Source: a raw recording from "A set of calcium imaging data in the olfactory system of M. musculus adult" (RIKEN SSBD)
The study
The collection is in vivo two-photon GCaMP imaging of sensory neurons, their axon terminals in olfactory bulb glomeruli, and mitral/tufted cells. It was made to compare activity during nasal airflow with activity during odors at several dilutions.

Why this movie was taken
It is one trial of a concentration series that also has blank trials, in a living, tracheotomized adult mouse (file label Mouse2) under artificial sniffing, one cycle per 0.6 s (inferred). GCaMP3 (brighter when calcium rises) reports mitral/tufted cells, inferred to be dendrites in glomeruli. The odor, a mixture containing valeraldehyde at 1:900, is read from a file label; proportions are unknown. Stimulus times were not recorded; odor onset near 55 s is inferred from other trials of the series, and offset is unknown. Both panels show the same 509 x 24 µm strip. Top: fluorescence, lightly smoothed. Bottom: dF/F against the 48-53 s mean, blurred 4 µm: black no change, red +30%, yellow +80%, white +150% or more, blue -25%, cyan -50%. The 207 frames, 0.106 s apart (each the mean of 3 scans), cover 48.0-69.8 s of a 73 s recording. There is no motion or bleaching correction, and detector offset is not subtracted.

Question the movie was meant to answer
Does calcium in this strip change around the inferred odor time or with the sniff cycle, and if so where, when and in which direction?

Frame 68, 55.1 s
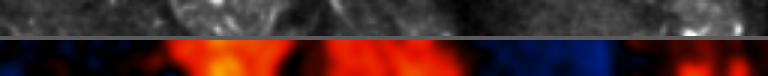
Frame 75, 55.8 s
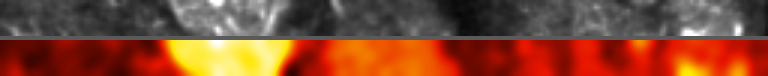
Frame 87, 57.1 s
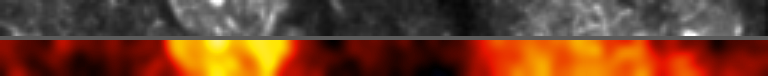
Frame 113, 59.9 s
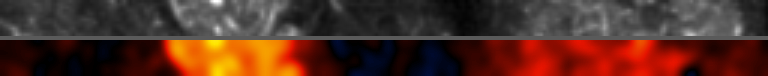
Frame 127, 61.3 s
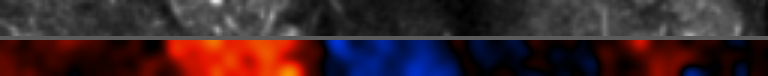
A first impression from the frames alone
Odor onset and odor end recruit different processes inside one glomerulus. Frames: at 55.1-56.7 s the rise is concentrated in two spots a few micrometres wide on the bright processes, and the neuropil on the opposite side rises less. At about 59.1-61.3 s the larger of these spots sits at or just below its mean while its surround is slightly raised, and at 61.3 s both spots read low. The late excitation then begins on the opposite side (61.7-62.1 s), and the two spots join only by about 62.9 s, when they become the hottest points. Established: tufts of one glomerulus share receptor input, but mitral, tufted and juxtaglomerular cells differ in drive and inhibition. Inference: individual cells in one glomerulus may follow an excitation, suppression, rebound course like the central tufts, while other cells respond mainly to odor end. The notes give only glomerular averages or 'parts'.

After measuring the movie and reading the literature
One glomerulus, two parts, two odor-response time courses
In one small smell-processing unit of one mouse's olfactory bulb, two bright processes reacted more than the opposite side when an odor began, and the opposite side was the more active one around the odor's presumed end, in all four odor trials examined; a no-odor trial showed only a much weaker trace of this.

What is missing comes first: no label identifies the cells, stimulus times are inferred, each condition has one trial, and axial focus was tested only by a proxy. The claim covers one apparent glomerulus in one mouse.

In 4 of 4 odor trials this glomerulus, about 41 µm across in the plane, does not respond as one unit. Two bright marginal processes exceed the opposite side just after odor onset, by 15 to 33 percentage points; at 61.6-62.8 s the opposite side exceeds them by 9 to 52. Both parts start within about a frame at onset, so that difference is in size. In the main movie the late rise begins on the opposite side at 61.57 s and reaches the bright processes at 62.20 s, one artificial sniff later. Only 1 of 4 trials shows that clear lead. At the highest dose the bright processes never rebound; at 1:2700 the lead is about a frame; for benzaldehyde it is ambiguous.

Several measurements weaken the story. The blank has a small difference of the same sign (+5.0 at onset, -3.4 around 62 s, -5.5 later), so airflow or valve change may contribute. At 1:2700 the bright processes are still the more active part at 59-61 s. Onset and late maps resemble each other slightly for benzaldehyde (r 0.25). The right process looks barely suppressed in the main movie, and without blur the processes are not the hottest late points.

The display could have distorted the result: the colour panel is blurred by 4 µm, the gray panel clips, frames average three scans, and the strip is only 24 µm tall with the left process at its edge. Unblurred pixels with clipping removed keep the pattern in all four odor trials. Lateral shift predicts a few percent. Small axial motion is not excluded.

The likeliest cause, untested, is that cells sharing this glomerulus differ in excitation and inhibition. The left process follows the central glomerulus (r 0.86-0.99 in 4 of 4), the right one does not consistently (r 0.03-0.97). Processes from another module, or mixed input, remain a serious rival. At the highest dose the opposite side climbs before the presumed odor end, so 'odor end' may be the wrong label.

The nearest paper opened shows diverse timing among sister tufted cells; OFF and decrement responses are also known. Only the example is new: fixed places with an onset/late split. Growth with dose rests on three trials. The source paper could not be opened.

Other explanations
1) Two glomeruli, mixed sensory input, or bright processes/juxtaglomerular cells of a neighbouring module at the rim: about 0.30. Seen for it: spots lie on lower and right margins, the strip is 24 µm tall, L tracks a glomerulus about 170 µm away. Mixed input occurs in about 5% of normal mouse glomeruli. Against: no boundary visible between the parts; both start within a frame at onset. Not decidable here.
2) An airflow or valve effect that differs between the parts: adds to, but does not by itself explain, the result (about 0.05 as full cause). The blank difference is +5.0 at onset and -3.4 at 61.6-62.8 s, against +14.8 to +33.0 and -9.0 to -51.5 with odor.
3) Blur, clipping, contamination, motion or focus: about 0.10. Unblurred, unclipped pixels keep the result. Lateral motion predicts at most 4.5%; Val 1:100 drifts up to 1.5 px in x, though the spots dim earlier. Focus was tested only by a sharpness proxy: in the quiet left field it stays at 0.88-1.14 of baseline in all five movies, with dips to 0.88-0.90 at 62.0-62.9 s in Val 1:2700, Bz and blank. No large field-wide defocus, but small axial motion remains possible. The target's own sharpness falls to 0.69-0.79 in Val 1:100, as expected when bright spots dim, and equally compatible with local defocus. Out-of-focus light may change the size of the difference.

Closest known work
Nearest: PMC6597857 (opened in part; Short & Wachowiak 2019): sister tufted cells of one glomerulus differ in inhalation-linked calcium dynamics. Same: diversity within one glomerulus, two-photon, artificial inhalation. Differs: single-inhalation timing; the passages read show no onset/late split of fixed places within a glomerulus. What is left as new is only this example.
PMC5890244 (opened in part): M72 sister cells, diverse and concentration-dependent excitation and inhibition. Differs: spikes, awake, first sniff only.
PMC3578271 (opened in part): juxtaglomerular cells with ON, OFF and inhibited responses, with pulse-length control for OFF. Differs: somata.
PMC6397952 (opened in part): mitral/tufted cells selective for concentration increments or decrements. Differs: not tied to one glomerulus in the passages read.
PMC6265328 (opened in part): microdomains in mixed glomeruli, about 5% in normal mice; presynaptic; bears on rival 1.
PMC8059884 (opened in part): glutamate and calcium of one glomerulus match closely and suppression is mostly in the input, which speaks against a purely inhibitory account. Whole-glomerulus signals.
PMC11908152 (opened in part): non-monotonic concentration responses; glomerular averages.
Dhawale et al. 2010 known by citation only.

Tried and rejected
- Clipped gray peaks as amplitude: replaced by unclipped pixels (84 of 2232 target pixels removed).
- Lateral motion as cause: too small. Focus: proxy only, not excluded.
- A consistent late lead: rejected, one sniff in 1 of 4 odor trials. My first report wrongly counted Val 1:100 as a second case.
- 'Absent in the blank', as first reported: withdrawn; weak same-sign difference.
- A different order at odor onset: rejected, within about one frame.
- Spots as the hottest late points: not so without blur.
- Right spot following the central glomerulus: fails in Val 1:100 (r 0.03) and is weak in Val 1:2700 (0.64).
- This glomerulus as uniquely heterogeneous: holds in Val 1:900 (block SD 9.9 vs 4.1, 3.3) and 1:100 (10.8 vs 0.8, 4.0), not 1:2700 (7.3 vs 1.9, 7.7); Bz not tested.
- One run returned no output and was repeated as a check.

